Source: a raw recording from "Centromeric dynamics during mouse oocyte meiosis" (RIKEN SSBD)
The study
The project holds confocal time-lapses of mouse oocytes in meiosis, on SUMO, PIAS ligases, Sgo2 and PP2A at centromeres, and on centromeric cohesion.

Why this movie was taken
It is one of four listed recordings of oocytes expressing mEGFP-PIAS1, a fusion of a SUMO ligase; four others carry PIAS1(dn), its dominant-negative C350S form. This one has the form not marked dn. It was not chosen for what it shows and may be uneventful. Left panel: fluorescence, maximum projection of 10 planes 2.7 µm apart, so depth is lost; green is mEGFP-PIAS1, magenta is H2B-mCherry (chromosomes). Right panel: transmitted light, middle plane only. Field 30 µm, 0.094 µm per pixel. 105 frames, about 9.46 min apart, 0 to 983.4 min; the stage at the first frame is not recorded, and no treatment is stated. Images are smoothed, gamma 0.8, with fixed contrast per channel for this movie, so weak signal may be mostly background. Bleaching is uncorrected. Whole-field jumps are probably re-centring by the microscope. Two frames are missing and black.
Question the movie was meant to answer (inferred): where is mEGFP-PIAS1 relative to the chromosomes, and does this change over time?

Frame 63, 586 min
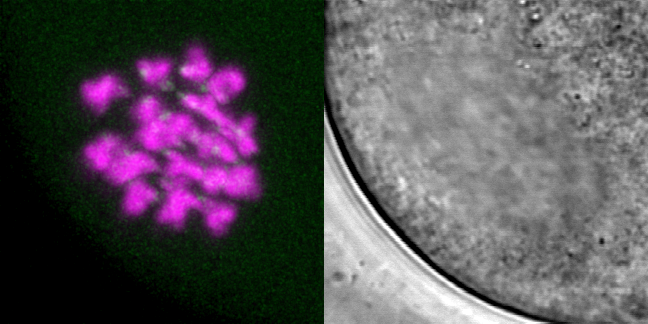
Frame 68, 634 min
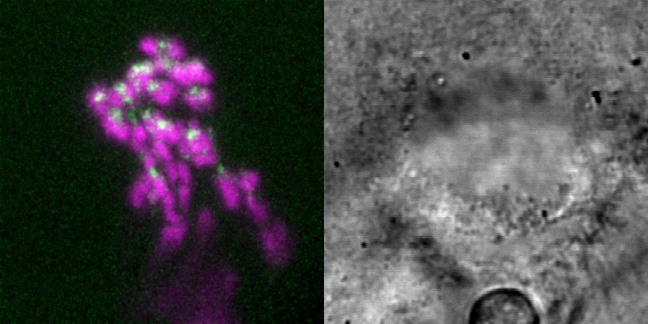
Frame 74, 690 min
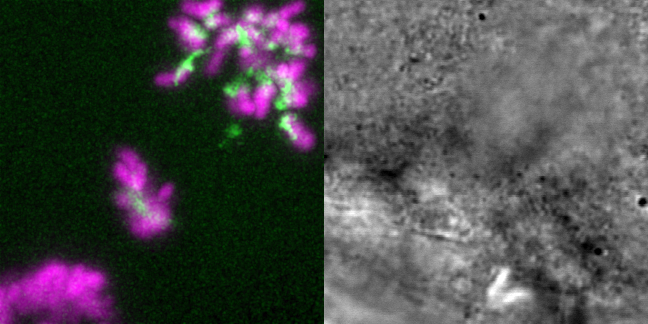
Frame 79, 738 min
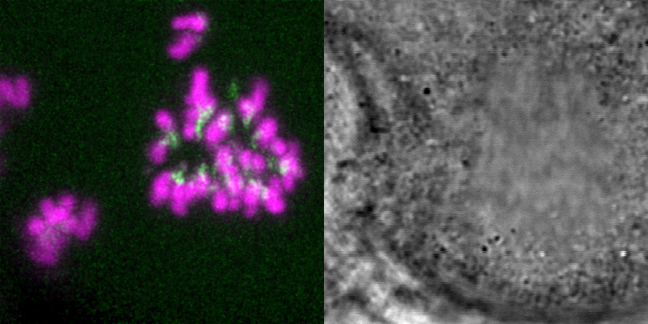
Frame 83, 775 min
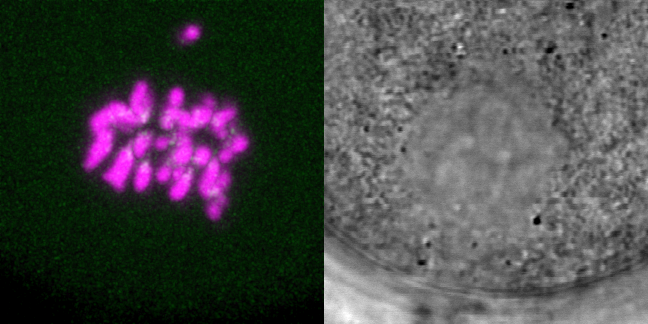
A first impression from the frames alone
PIAS1-rich, H2B-poor threads link the retained set to the laggards. Frames: at 662 to 671 min at least two mEGFP-PIAS1 threads, some about 5 µm long, run from the retained set to the laggards with little or no H2B along them. One starts where a chromosome tip ends. By 681 to 690 min no thread spans the gap, and a rod with a PIAS1-rich tip lies on the retained side. Known: stretched, nucleosome-poor DNA threads occur in anaphase, and the related PIASy modifies topoisomerase II and supports centromere decatenation. Inference: the threads may be stretched centromeric DNA or cohesin-linked material carrying a SUMO ligase, which would tie PIAS1 to resolving the laggards. Midzone microtubule bundles remain a real alternative. I have moderate confidence in the threads and low confidence in their identity.

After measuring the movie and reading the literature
SUMO ligase threads on egg chromosome ends
In 2 of 3 dividing mouse eggs expressing a tagged SUMO ligase (PIAS1), micrometre-long threads of it with little histone extend from chromosome ends; in one egg they crossed the gap to lagging chromosomes, but in the other they appeared over an hour after a thread-free separation, so what they are made of, and whether they hold chromosomes back, is untested.

The movie cannot say what the threads are made of: there is no DNA, centromere, tubulin or PICH label, no single plane and no drug test. What it does show is clear. As one egg divides in meiosis I with lagging chromosomes, thin lines of mEGFP-PIAS1 cross the gap in frames 70-73. Along the left thread in frame 72 green reaches 249 while H2B is 9-31, against about 158 on the adjoining chromosome; a line 2 µm aside in frame 71 shows background. The thread is about 4 µm long. Contact with the laggards is apparent for some threads, not all, and in a maximum projection of planes 2.7 µm apart apparent contact is not proof.

Bridging threads were seen in 1 of 5 dividing eggs, 1 of 3 with this fusion. Chromosome-end threads were seen in 2 of 3 dividing PIAS1 eggs. In L3, anaphase is thread-free although a chromosome briefly lies between the sets. About 65-95 min later PIAS1 caps one end of individual chromosomes, and as they scatter threads trail from these ends, several µm long, within one set. The main egg also has threads among retained chromosomes at 690-719 min, after the gap cleared. Bridges between homologues therefore do not explain all threads. I infer, at about 50%, that material at the PIAS1-rich, perhaps centromeric, end is pulled out by the spindle.

Several measurements weaken this. L3 threads carry more H2B signal (32-50 above background, against 16-27 in the main gap), so the two may differ. L9 has only stubs. In the main egg PIAS1 is on chromosomes before clear separation, in L3 after it. The automatic counter also fires in L9 and in undividing L14. The dominant-negative fusion shows no threads in 2 eggs, but no bound signal either, so it tests nothing here.

A second feature was not in the finding: a diffuse PIAS1 patch between the sets in 3 of 3 dividing PIAS1 eggs. L3's measures 4.0 x 1.6 µm with no H2B; L9's is faint; main's overlaps laggards, so part may be chromosomal. The likely site is the spindle midzone, which makes microtubule coating the main rival (25%). Worm oocytes show SUMO and the PIAS orthologue in the anaphase central spindle.

The likely source, Ding et al. 2018, known only through a check, reports that PIAS maintains pericentromeric cohesin after anaphase I; I could not open it. Nothing I opened describes PIAS1 threads. All eggs express a tagged, possibly excess protein. CREST, tubulin, DNA and PICH staining, with brief nocodazole, would decide.

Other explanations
1. PIAS1 coats kinetochore or midzone microtubules (about 25%). For: a patch between the sets in 3 of 3 dividing PIAS1 eggs; threads run roughly along the presumed spindle axis. Against: threads begin at chromosome ends and are beaded; the rest of the spindle, including at metaphase I, is unlabelled. Transmitted light resolves no fibres. Untested: tubulin, cold, nocodazole.
2. True ultrafine bridges between homologues, PIAS1 aiding resolution (about 15%). For: spanning, H2B-poor, transient, next to laggards; SUMO-TOP2A-PICH-PIASy biology. Against: similar threads in L3 after thread-free anaphase, and in main after the gap cleared. The two eggs could have different structures, so not excluded for frames 70-73. Untested: DNA, PICH, BLM.
3. Sister centromeres stretched after early cohesion loss, a sub-case of the best reading: pairs joined by a green strand in L3 frames 67-68 fit. Chromatids not counted.
4. Artefact (about 10%). Bleed-through is contradicted (green peaks where magenta is low); noise is contradicted by the control line and four consecutive frames. Not excluded: overexpression aggregates; projection joining unconnected pieces; motion between colour exposures or planes.

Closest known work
Nearest opened: PMC12436617, citing Ding 2018: SUMO/PIAS maintain pericentromeric cohesin after anaphase I in oocytes, targets unknown. Same system and stage. Left as new, if not in Ding 2018: thread-shaped, H2B-poor PIAS1 on chromosome ends, and the patch between the sets.
PMC6679583 (opened): in C. elegans oocytes SUMO diffuses through the central spindle in anaphase I and the PIAS orthologue GEI-17 is similarly located. Close to the patch, which is therefore less new; different species and kinetochores; no chromosome-end threads in the passages read.
PMC8565832 (opened): mitotic review; PICH binds SUMOylated proteins, centromeric PIASy promotes SUMOylation of PICH and TOP2A. Passages read do not put a PIAS protein on threads.
Abstracts only: PMC4207608 (Top2 and heterochromatin threads, fly oocytes), PMC3338505 (BLM/PICH centromeric bridges), PMC10497417 (SUMO-NIP45, catenanes).

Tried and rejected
Bleed-through and noise: contradicted by line profiles and a parallel control line. Bridge as sufficient cause of all threads: rejected, since L3 threads follow a thread-free anaphase. Transmitted light: uninformative. Thread counter: positive in 11 main and 23 L3 frames, 0 in two dn movies; but also positive in 13 L9 frames and 20 frames of undividing L14, and on L3's midzone patch (frame 58). It is not specific; I rely on profiles and inspection, and the dn zeros used a fixed threshold under different display contrast. A stricter counter gave similar main frames (gap objects 70-73). PIAS1(dn) as an activity test: rejected, no visible bound signal. L14 as an anaphase test: never divides. First statistics script failed, rerun. dn L21 and L19 not opened (limit). No tool calls remained for further tests.

